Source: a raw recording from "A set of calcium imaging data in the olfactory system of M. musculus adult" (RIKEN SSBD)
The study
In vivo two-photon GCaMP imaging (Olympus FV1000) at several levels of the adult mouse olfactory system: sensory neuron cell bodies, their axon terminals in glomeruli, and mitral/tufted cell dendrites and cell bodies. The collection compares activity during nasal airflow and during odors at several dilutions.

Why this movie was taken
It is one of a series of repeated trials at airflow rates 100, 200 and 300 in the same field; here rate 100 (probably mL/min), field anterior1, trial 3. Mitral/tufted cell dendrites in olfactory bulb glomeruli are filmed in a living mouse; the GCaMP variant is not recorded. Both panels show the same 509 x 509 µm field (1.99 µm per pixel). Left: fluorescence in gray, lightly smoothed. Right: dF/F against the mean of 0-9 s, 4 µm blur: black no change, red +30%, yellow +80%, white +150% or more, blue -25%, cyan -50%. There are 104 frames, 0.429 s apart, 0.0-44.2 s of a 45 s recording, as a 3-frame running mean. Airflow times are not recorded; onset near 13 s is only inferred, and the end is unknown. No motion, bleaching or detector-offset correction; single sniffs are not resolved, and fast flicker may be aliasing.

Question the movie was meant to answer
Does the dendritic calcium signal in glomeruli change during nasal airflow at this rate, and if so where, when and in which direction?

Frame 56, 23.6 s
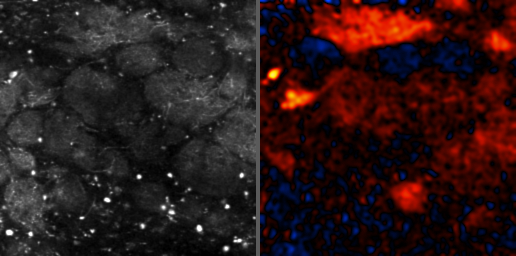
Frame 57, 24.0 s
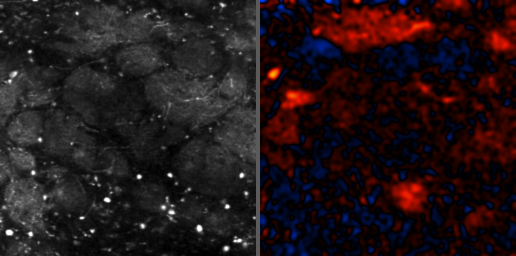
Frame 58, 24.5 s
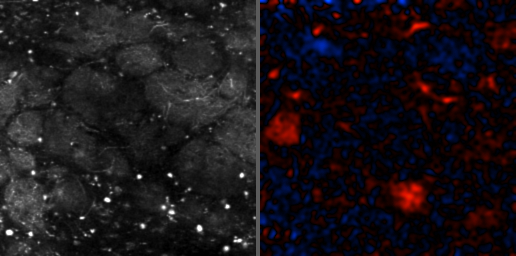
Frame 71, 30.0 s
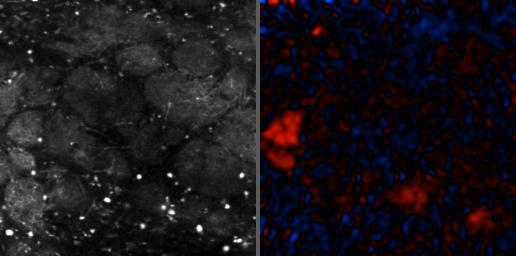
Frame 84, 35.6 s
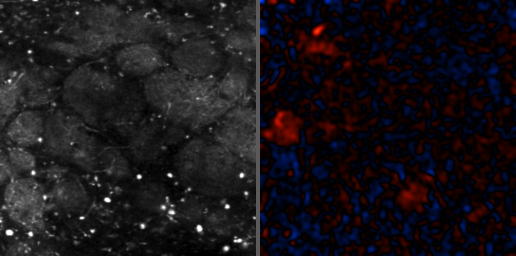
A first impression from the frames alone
A tuft nearly silent during the surge becomes active as the other glomeruli shut down. Seen: this glomerulus stays near its mean at 13.3-13.7 s beside strongly active neighbours and gains at most about 10-15% around the peak, which scattered light could explain. It lifts off its mean near 23.6 s, fills its tuft by 24.5 s, reaches about 25% at 27.5-28.7 s and is near its mean again by 38.6 s. Earlier notes record the same post-collapse rise in repeat trials and a larger one in single higher-flow trials. Inference: a slow off-response, release from lateral inhibition, or receptor neurons recruited when flow stops. Mitral/tufted off-responses are known for odor. A roughly 15 s one tied to the end of presumed airflow, in a tuft with no on-response, would be less expected.

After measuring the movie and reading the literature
A glomerulus that wakes when airflow appears to stop
In one mouse smell-centre field, one cluster of nerve-cell branches that barely reacts while air seems to be flowing through the nose becomes active for about 10 to 20 seconds around the time its neighbours fall silent, in all six recordings checked.

Whether this is a response to the end of airflow cannot be settled here: valve times are not logged, flow duration appears not to vary, and there is no trial without flow. What can be settled is that the late rise is real.

In this field nearly every glomerulus brightens at about 13 s, settles to a plateau and loses most of its remaining signal at about 24 s. One round glomerulus near the left edge does the opposite. In the surge it gains only 11-12%, against +169% in its right neighbour, and its core gains less than the whole region, as spilled light would give. It stays flat through the plateau, then rises as the others go quiet: half-rise at 24.5 s, peak 36% at 28.3 s, near baseline by 38 s.

The same late rise appears in 6 of 6 movies, after subtracting light from the surrounding ring, at 18-46% against no more than 2.9% in any equal pre-stimulus window. Drift stays within 0.3 pixel, bright puncta keep their brightness, and the signal has the outline of a glomerulus. The projection, 3-frame averaging and dF/F display could not create it: it is present in the gray panel, and averaging shifts an onset by at most about 0.43 s.

The rise is steepest within about 1 s of the collapse in 5 of 6 movies, which favors an off-type response. Against strict locking, it starts 0.5-2 s early in 3 of 6, so a response delayed from flow onset remains possible. It is not unique: two other patches rise late in 6 of 6, one weakly and one already active during the plateau in all four rate-100 trials. Full return to baseline by 38 s is seen in 1 of 6. The rise is larger in the single 200 and 300 trials (late means 43% and 50%, against 20-28%), which suggests but does not show a rate effect.

Mechanism is untested. The target is not consistently suppressed during the plateau, and one often-dimmed glomerulus (195,55) never rebounds. Yet (68,200) dips in 3 of 6 and rises later in 6 of 6, and (52,48), strongly dimmed at rate 100, ends slightly above baseline. Release from inhibition and receptor neurons recruited when flow stops are both open; glutamate imaging in other work found tuft suppression mostly inherited from input.

The nearest paper opened, PMC13066794, reports long-lasting off-responses of mouse mitral/tufted glomeruli to odor. What is left as new is a similar event in an airflow-only series, in one glomerulus of one field. The presumed source paper could not be read. Logged valves, varied durations and imaging of sensory terminals would decide.

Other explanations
1. Response delayed about 9-11 s from flow onset: about 0.2. For: flow duration appears constant, and 3 of 6 trials start 0.5-2 s early. Against: steepest rise within about 1 s of the collapse in 5 of 6.
2. Spontaneous activity: under 0.03. Against: 6 of 6 at the same time; no pre-stimulus 6-s window above 3.1% raw. It is a fair worry for the small glomerulus below, which fluctuates 20-30% before stimulus.
3. Motion, focus, bleaching, display scaling or averaging: under 0.02. The 3-frame mean can shift an onset by only about 0.43 s; the dF/F panel is not needed, as the rise is in the gray panel.
4. Scattered light: can explain the onset bump, not the late rise, since the right neighbour is then at -5 to +1%: under 0.02.
5. Carry-over of on-activity: fits (148,196), active at onset, plateau and late, not the target.
6. A change of breathing or arousal after flow: about 0.05 as the trigger; no breathing trace, and most of the field stays flat late.

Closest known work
Nearest: PMC13066794 (opened in part): two-photon imaging of mitral/tufted dendrites in mouse glomeruli. Same: distinct glomerular populations respond at stimulus end, OFF patterns anticorrelate with ON and outlast the stimulus; authors suggest release of inhibition and possible cortical feedback. Differs: 5-s odors, not nasal airflow at set rates. Left as new: such a response in an airflow-only series, in one glomerulus, 6 of 6 trials.
PMC3578271 (opened in part): juxtaglomerular cells with OFF responses; varied odor duration proved offset locking. Differs: local cell bodies, odor.
PMC8059884 (opened in part): glutamate and calcium in mitral/tufted tufts; suppressive calcium responses nearly always accompanied by reduced glutamate; clean-air inhalation can lower glutamate. Favors an input origin. Differs: odor; no off-only airflow case in the passages read.
PMC3027679 (opened in part): rat mitral/tufted recordings with deodorized flow on/off and at several rates. Differs: electrophysiology; no off-response in the passages read.
PMC8691435 (abstract only): honey bee glomerular responses to clean air pulses.

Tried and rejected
Drift, focus and brightness artefacts: not supported. Scattered light: ring correction leaves the late rise at 18-46%. Strict locking to the collapse: fails in 3 of 6. Uniqueness: rejected, (68,200) and (218,218) also rise late in 6 of 6. My first draft called (218,218) alike; a check shows plateau activity in 4 of 4 rate-100 trials, so that was too strong. My first draft also said suppressed glomeruli do not rebound; a check shows (52,48) slightly raised at 38-44 s in 5 of 6, so only (195,55) speaks against rebound. Ten searches found no mitral/tufted off-response to airflow alone, in a limited open collection.

